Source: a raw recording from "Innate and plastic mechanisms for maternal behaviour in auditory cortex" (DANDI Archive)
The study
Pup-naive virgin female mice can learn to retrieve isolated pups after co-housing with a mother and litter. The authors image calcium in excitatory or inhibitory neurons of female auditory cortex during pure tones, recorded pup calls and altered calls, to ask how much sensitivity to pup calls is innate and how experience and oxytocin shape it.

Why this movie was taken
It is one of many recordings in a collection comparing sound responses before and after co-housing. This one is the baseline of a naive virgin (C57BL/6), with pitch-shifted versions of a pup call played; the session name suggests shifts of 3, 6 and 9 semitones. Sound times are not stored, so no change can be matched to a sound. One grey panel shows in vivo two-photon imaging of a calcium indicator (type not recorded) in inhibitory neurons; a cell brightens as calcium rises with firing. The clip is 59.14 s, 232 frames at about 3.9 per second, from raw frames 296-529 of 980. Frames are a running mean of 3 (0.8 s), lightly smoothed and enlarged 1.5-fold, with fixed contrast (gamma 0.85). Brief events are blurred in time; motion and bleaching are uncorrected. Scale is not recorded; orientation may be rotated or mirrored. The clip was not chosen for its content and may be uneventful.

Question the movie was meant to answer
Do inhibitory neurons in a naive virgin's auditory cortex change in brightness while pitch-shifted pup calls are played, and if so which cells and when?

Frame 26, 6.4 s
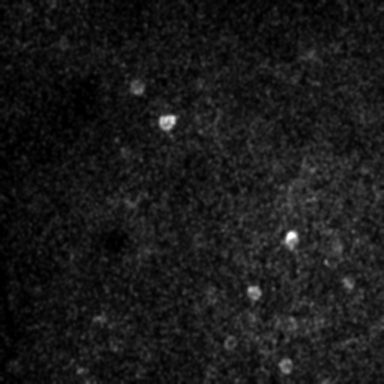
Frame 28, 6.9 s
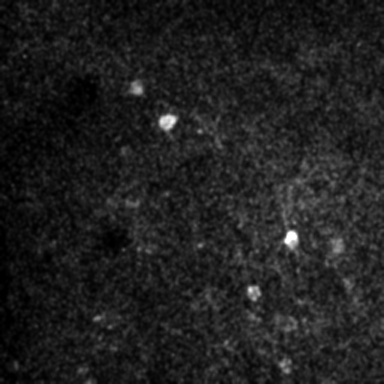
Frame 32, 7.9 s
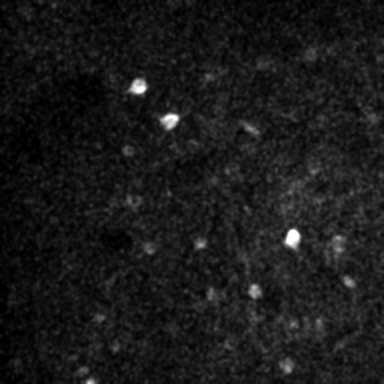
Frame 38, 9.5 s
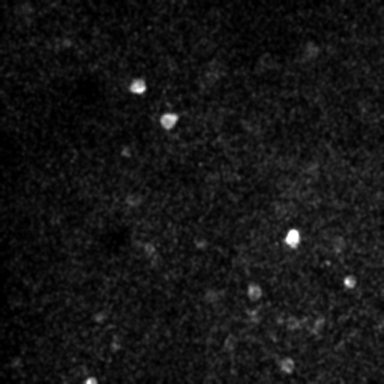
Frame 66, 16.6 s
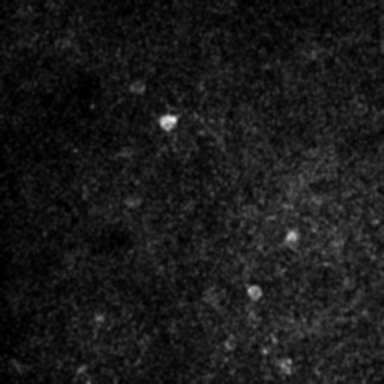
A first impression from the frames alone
The pattern of recruited cells may repeat every third surge, as if three sounds were played in a fixed order. Seen: surges 1 and 4 (about 7 and 38 s) share strong uppermost and compact neurons, a distinct neuron beside the compact one, and an active cell at the lower-left border. Surges 2 and 5 (about 17 and 48 s) share a strong small lower-left profile, a weak or falling uppermost neuron, and brightening of the small cell below the round neuron. The session name suggests three shifts of 3, 6 and 9 semitones. Inference: the repeat could reflect which shift was played, meaning different inhibitory cells prefer different versions before any maternal experience. The match is imperfect: surges 3 and 6 agree poorly, the compact neuron behaves differently in 2 and 5, and two repeats can easily agree by chance. The order and number of sounds are unknown.

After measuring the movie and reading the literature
Brain responses to shifted pup calls repeat in threes
In three recordings from two mice with no pup experience, the hearing cortex tends to light up every 10 seconds while altered pup calls play, and the spatial pattern usually looks most like the one three sounds earlier, as if three sounds were played in rotation; the sound order itself could not be checked.

What cannot be tested comes first: the order, identity and loudness of the sounds are not stored, and each clip shows five or six of about 24 presentations. Any link from pattern to sound is inference.

The first reader thought the cast of active cells repeated every third surge. The surges are real, six of them exactly 40 frames apart. Of six named cell claims, three hold: the cell beside the compact neuron and the border cell in surges 1 and 4, and the small lower-left profile in 2 and 5. The uppermost and compact cells are not specific, and the cell below the round neuron brightens in 4 and 5 instead. Surges 3 and 6 do not match. Only 3 of 6 surges have their lag-3 partner as best match, and six trials can never give p below 0.067.

Two pitch-shift recordings from a second mouse, NV33, add weight. With unconstrained peak detection, 15 of 17 expected presentations peak at the same phase of a 40-frame raw clock, though 6 of 21 peaks are off it. Early response maps resemble those three presentations earlier: joint p about 0.003, and 0.018 without the index movie. The partner is best match in 10 of 16 presentations. Lags 1, 2 and 4 and between-surge windows show nothing. Removing a scaled common map does not abolish the repeat (neuropil joint p 0.0006, 12 of 16), so it is not simply stronger and weaker copies of one response. The strongest class sits at the same cycle position in 3 of 3 movies. Three tone or tempo movies show no such repeat, but their schedules are unknown.

Much speaks for caution. Cell bodies alone fall to p=0.077 without one NV33 movie. Longer windows weaken the effect and late windows give none. One NV33 response is three times its partner (10.7 against 3.6). Small image jumps accompany surges 1 and 4 and may aid their late match. Averaging, smoothing and contrast cannot create a 30-second repeat; the short excerpts limit its certainty.

The best reading is ordinary: three shifted calls, as in 6st_3st_9st, played in fixed order, with partly characteristic early responses, mainly in diffuse fluorescence. That single inhibitory cells prefer particular shifts is not established. The source paper could not be opened. The nearest paper opened, PMC6997498, already covers PV neurons and call variants. What is left is a recovered clock and a probable three-sound order, in two mice.

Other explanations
(a) Chance agreement of two repeats. Not excluded in any single movie (p floor 0.067); joint p about 0.003, about 0.012 corrected for four lags, and weaker in longer windows. 8-10%.
(b) Movement or arousal. Jumps accompany surges 1, 4 and 5. Could explain the late 1-4 match of border and upper cells (about 40% as a contributor there); jumps at 5 do not fit a period of three. Locomotion was not recorded; NV33 movement was registered but not tested trial by trial. 5% as the whole explanation.
(c) Four sounds or random order. No lag-4 excess (p 0.60-0.83 across measures); NV33 presentations 15 and 19 differ threefold (25.7 against 8.6). A random order that happens to look cyclic is part of (a). 6%.
(d) Gain only (one sound louder or nearer best frequency). Amplitude alone does repeat at lag 3 (p=0.0038), but the pattern repeat survives removal of a scaled common map. Only a single common map was removed, so saturating gain is not excluded. Loudness differences could still underlie the different maps. 20% as the main content.
(e) Drift, bleaching, averaging, projection or excerpting. Drift favours lag 1, which is not raised. Running means of 3 or 5 frames and sub-pixel smoothing cannot create a 120-frame repeat; there is one plane, no projection, and contrast is fixed. Excerpting cannot create it but leaves only 2 repeats per class. Below 2%.

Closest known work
Nearest opened: PMC6997498 (passages). Naive and trained female mice, pup wriggling calls and frequency-modulated variants, targeted recordings of PV+ neurons that respond to tones and natural sounds, and decoding of vocalization identity. Same: call variants in auditory cortex, inhibitory neurons recorded. Differs: learning task, spikes, audible wriggling calls with speed-up morphs, no semitone shifts. Left as new: only the clock and probable three-sound order read from these recordings, and an early lag-3 repeat in 3 movies of 2 naive virgins.
PMC4073926 (passages opened): rat A1 units respond reliably and selectively to vocalizations and transformed versions. Differs: rat, not cell-type specific, temporal transforms.
PMC13321355 (passages opened): naive virgins, experienced virgins and mothers, brain-wide Fos to pup calls. Differs: no imaging in time, no altered calls in the passages read.
PMC8387235 (passages opened): co-housing work with auditory cortex photometry; matched passages contain no inhibitory imaging of pitch shifts.
PMC11538960 (listing only): two-photon responses to vocalizations in young mice.
PMC4460767 (listing only): VIP inhibitory neuron response properties in auditory cortex.

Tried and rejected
My first clock figure (rise 2-4 frames after each multiple of 40) searched only near expected times and was partly circular; replaced by unconstrained peak detection. Index movie alone: floor p=0.067. Late window: no support (index values in a check invalid). Scanning all phases of a 40-frame grid: tone and tempo movies reach z 1.2-1.8 somewhere, so single-movie z values are not convincing. Frame-by-frame similarity at lag 120: 0.068, 0.017, 0.023 in pitch movies, -0.013 to -0.056 in the others. A general cell-level repeat: not robust to dropping one movie (p=0.077). Four-sound cycle: no support. Not possible: full recordings (about 24 presentations each), stimulus order, source paper.

